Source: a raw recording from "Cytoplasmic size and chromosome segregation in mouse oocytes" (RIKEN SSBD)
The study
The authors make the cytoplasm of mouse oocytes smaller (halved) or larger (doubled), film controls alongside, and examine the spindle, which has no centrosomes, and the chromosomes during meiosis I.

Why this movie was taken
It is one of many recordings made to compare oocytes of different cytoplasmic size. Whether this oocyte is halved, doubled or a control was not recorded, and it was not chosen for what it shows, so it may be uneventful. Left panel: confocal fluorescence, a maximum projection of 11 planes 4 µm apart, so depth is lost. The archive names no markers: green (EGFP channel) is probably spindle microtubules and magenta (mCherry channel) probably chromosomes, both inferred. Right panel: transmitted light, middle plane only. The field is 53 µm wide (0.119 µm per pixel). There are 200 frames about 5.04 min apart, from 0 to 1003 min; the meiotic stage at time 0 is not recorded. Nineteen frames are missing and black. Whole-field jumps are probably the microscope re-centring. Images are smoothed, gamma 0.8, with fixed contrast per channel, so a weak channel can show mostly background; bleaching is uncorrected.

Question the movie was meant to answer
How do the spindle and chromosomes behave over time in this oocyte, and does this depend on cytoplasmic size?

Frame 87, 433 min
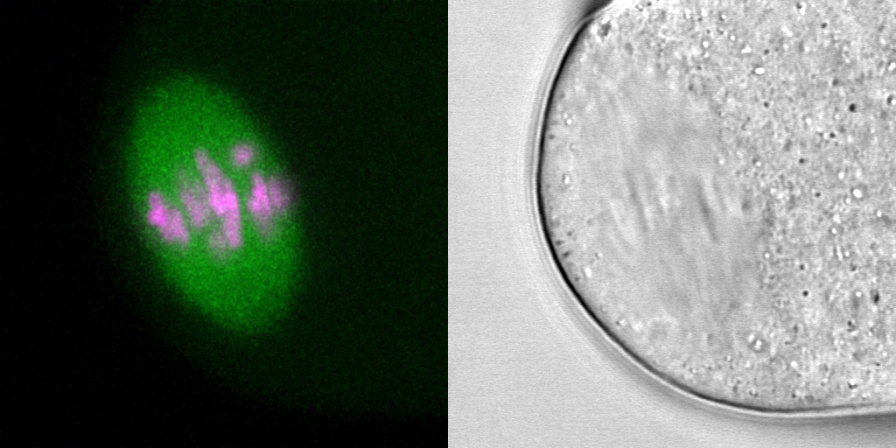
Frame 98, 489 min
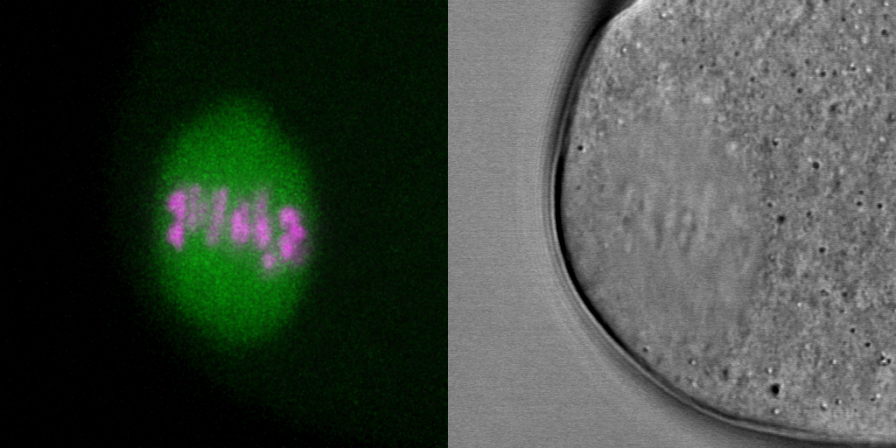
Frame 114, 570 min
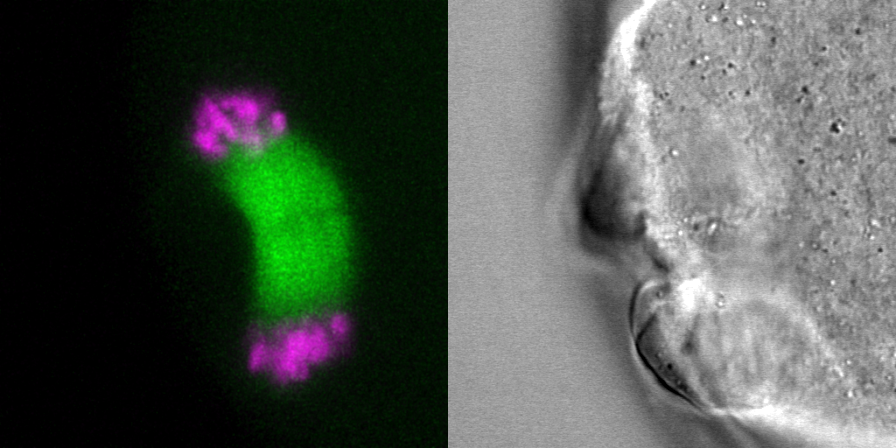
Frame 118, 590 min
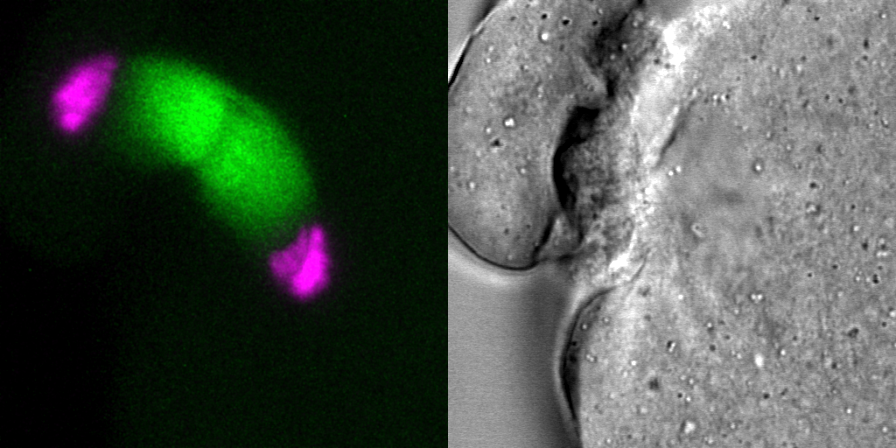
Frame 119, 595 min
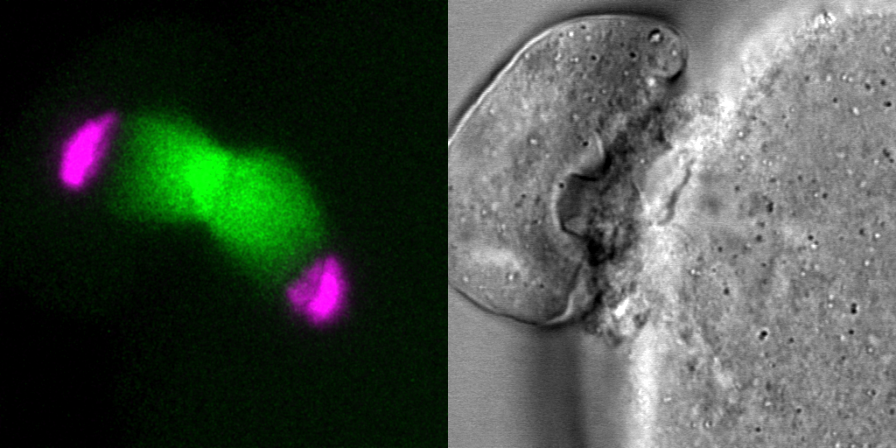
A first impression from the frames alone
Anaphase I starts within about 40 min of renewed plate disorder. Seen: the tidy plate at 489 min loosens. A bivalent strays at 494-504 min, and bivalents spread over about 16 µm at 509-514 min. At 544 min they are regrouped but still about 13-14 µm deep, and homologues have split by 554 min. Known: meiosis I attachments are repeatedly remade, and the oocyte checkpoint tolerates some misalignment. Inference: APC/C was probably already active, or restraint was weak, while bivalents were still moving. This is the behaviour expected of a large cytoplasm, but the size class is unrecorded. Tilt of the plate in the projection could inflate the spread.

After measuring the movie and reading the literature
Brief plate loosening before egg chromosomes separate
About 40 minutes before this one mouse egg cell separated its paired chromosomes, their line-up looked looser for about 15 to 20 minutes, and it had largely, though not completely, tightened again before separation; how much was real movement and how much a tipping of the plate cannot be settled from flattened images.

The finding says that the metaphase I plate of this mouse oocyte loosened and that homologues separated within about 40 minutes. What decides its meaning, tracking bivalents in depth and reading APC/C activity, cannot be done here: only maximum projections exist, with no such reporter and no recorded cell size.

The loosening is there. The middle of the plate was 13.0-14.9 µm deep at 499-514 min, against 9.8±1.4 µm in the 15 readable frames of earlier metaphase, none of which reached the 14.1 µm mean. Changing the threshold or removing in-plane skew does not abolish it. One bivalent end visibly strays at 494 min. Homologues were unsplit at 549 min and in two sets at 554 min. The reader's 16 and 13-14 µm are right as full extents.

Two limits apply. The tidy plate at 489 min was a brief low after a swing from 8.0 to 12.2 to 7.3 µm within 15 minutes. And the plate then largely regrouped: 11.3 µm in the last four frames, about one standard deviation above baseline, with 3 of 15 baseline frames as deep. No laggard is obvious.

Could projection have made it? In part. The middle doubled while the edges hardly changed, the outline of a tipped disc; the spindle was turning in plane, and another movie shows a flat plate becoming scattered spots when end-on. Yet 0 of 480 simulated flat discs tilted up to 40° matched frames 101-103, whereas 4 of 240 scattered plates did. That disfavours tilt alone but also shows that neither simple model fits, and projected spindle length does not track depth. Real movement plus some tilt is my reading, at about 60%.

It is not seen clearly in the other movies: one plate stays flat, one widens slightly as its spindle foreshortens, and one is end-on.

The checkpoint inference is untested. That APC/C is active while bivalents still move is established: securin destruction starts before full alignment, over two hours before separase acts. One measurement favours the reader: full plate extent 30-35 minutes before the split was 13.9-14.8 µm, above published controls (11.23±1.4) and nearer softened oocytes (13.37±3.1), although that study excluded tilted spindles. The source abstract says cytoplasmic dilution weakens restraint of anaphase; the paper could not be opened. Nothing here shows that this oocyte was large or weakly restrained. I score it low: a single excursion of a known kind of plate movement.

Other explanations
1. Projection tilt alone (about 25%). For: lens outline, in-plane turning, elliptical sets, and other4, where a flat plate seen end-on becomes scattered spots. Against: 0 of 480 flat simulations reproduce frames 101-103, though tilts above 40° were not in that run; an earlier grid with 50° also gave those frames about 99% weight on scatter of at least 1.5 µm. Beyond 40° the projected spindle should be under 24.8 µm, against about 27 seen, assuming a true length of 28.5.

2. Anaphase with still imperfect alignment because restraint was weak in a large cytoplasm (about 10%). For: the source abstract makes this general claim; depth stays about 1 SD above baseline up to the split, and full extent 30-35 min before it is 13.9-14.8 µm, above published controls (11.23±1.4 µm) and nearer to softened oocytes (13.37±3.1). Against: 3 of 15 baseline frames are as deep; the published set excluded tilted spindles and my threshold mask includes blur; no obvious laggard; size unrecorded and circle fits unstable at 56-69 µm.

3. Loosening as an early mechanical effect of falling Cdk1 or lost cohesion (about 3%). For: timing. Against: separase acts only from about 30 min before polar body extrusion, and the plate retightens.

4. Segmentation, focus or bleaching (under 2%). Threshold changes do not remove it and it is visible by eye.

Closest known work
Nearest: PMC8280194 (opened; passages only). In mouse meiosis I, securin and cyclin B1 destruction start before full alignment, securin more than 2 h before separase activation. Same: covers 'APC/C probably already active while bivalents still moved'. Left over: a transient loosening of a formed plate about 40 min before the split, seen once.

PMC7125192 (opened; passages only). Plate bounding width 30 min before anaphase is 11.23±1.4 µm in controls, 13.37±3.1 in softened oocytes; 15-21% of controls have misaligned chromosomes and softened oocytes still enter anaphase. This oocyte's comparable full extent is 13.9-14.8 µm, not close to controls as I first wrote from a 95% range. Differs: only spindles parallel to the image plane, softened not resized.

PMC3898714 (opened; passages only). Many bivalents need error correction; the oocyte checkpoint responds weakly to a few misaligned chromosomes. Same idea, different experiment.

PMC7072534 (opened): only its reference list matched, citing Lane, Yun and Jones 2012, whose title says APC timing is predicted by attachment, not alignment; not found. PMC12457643 (opened): same group, used for the citation. PMC2082075 (opened): no match.

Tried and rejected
Spindle-length foreshortening as a tilt gauge: no correlation. Bivalent centres: 7-13 of an expected 20 found, so not used. Circle-fit diameter: unstable. First simulation with additive blur replaced by maximum projection, then varied over disc radius, bivalent length and tilt; no version fits the thin edges well. Comparing only with frames 87-90 to claim full recovery: withdrawn, since the whole baseline is shallower. MII chromosomes viewed, not counted.

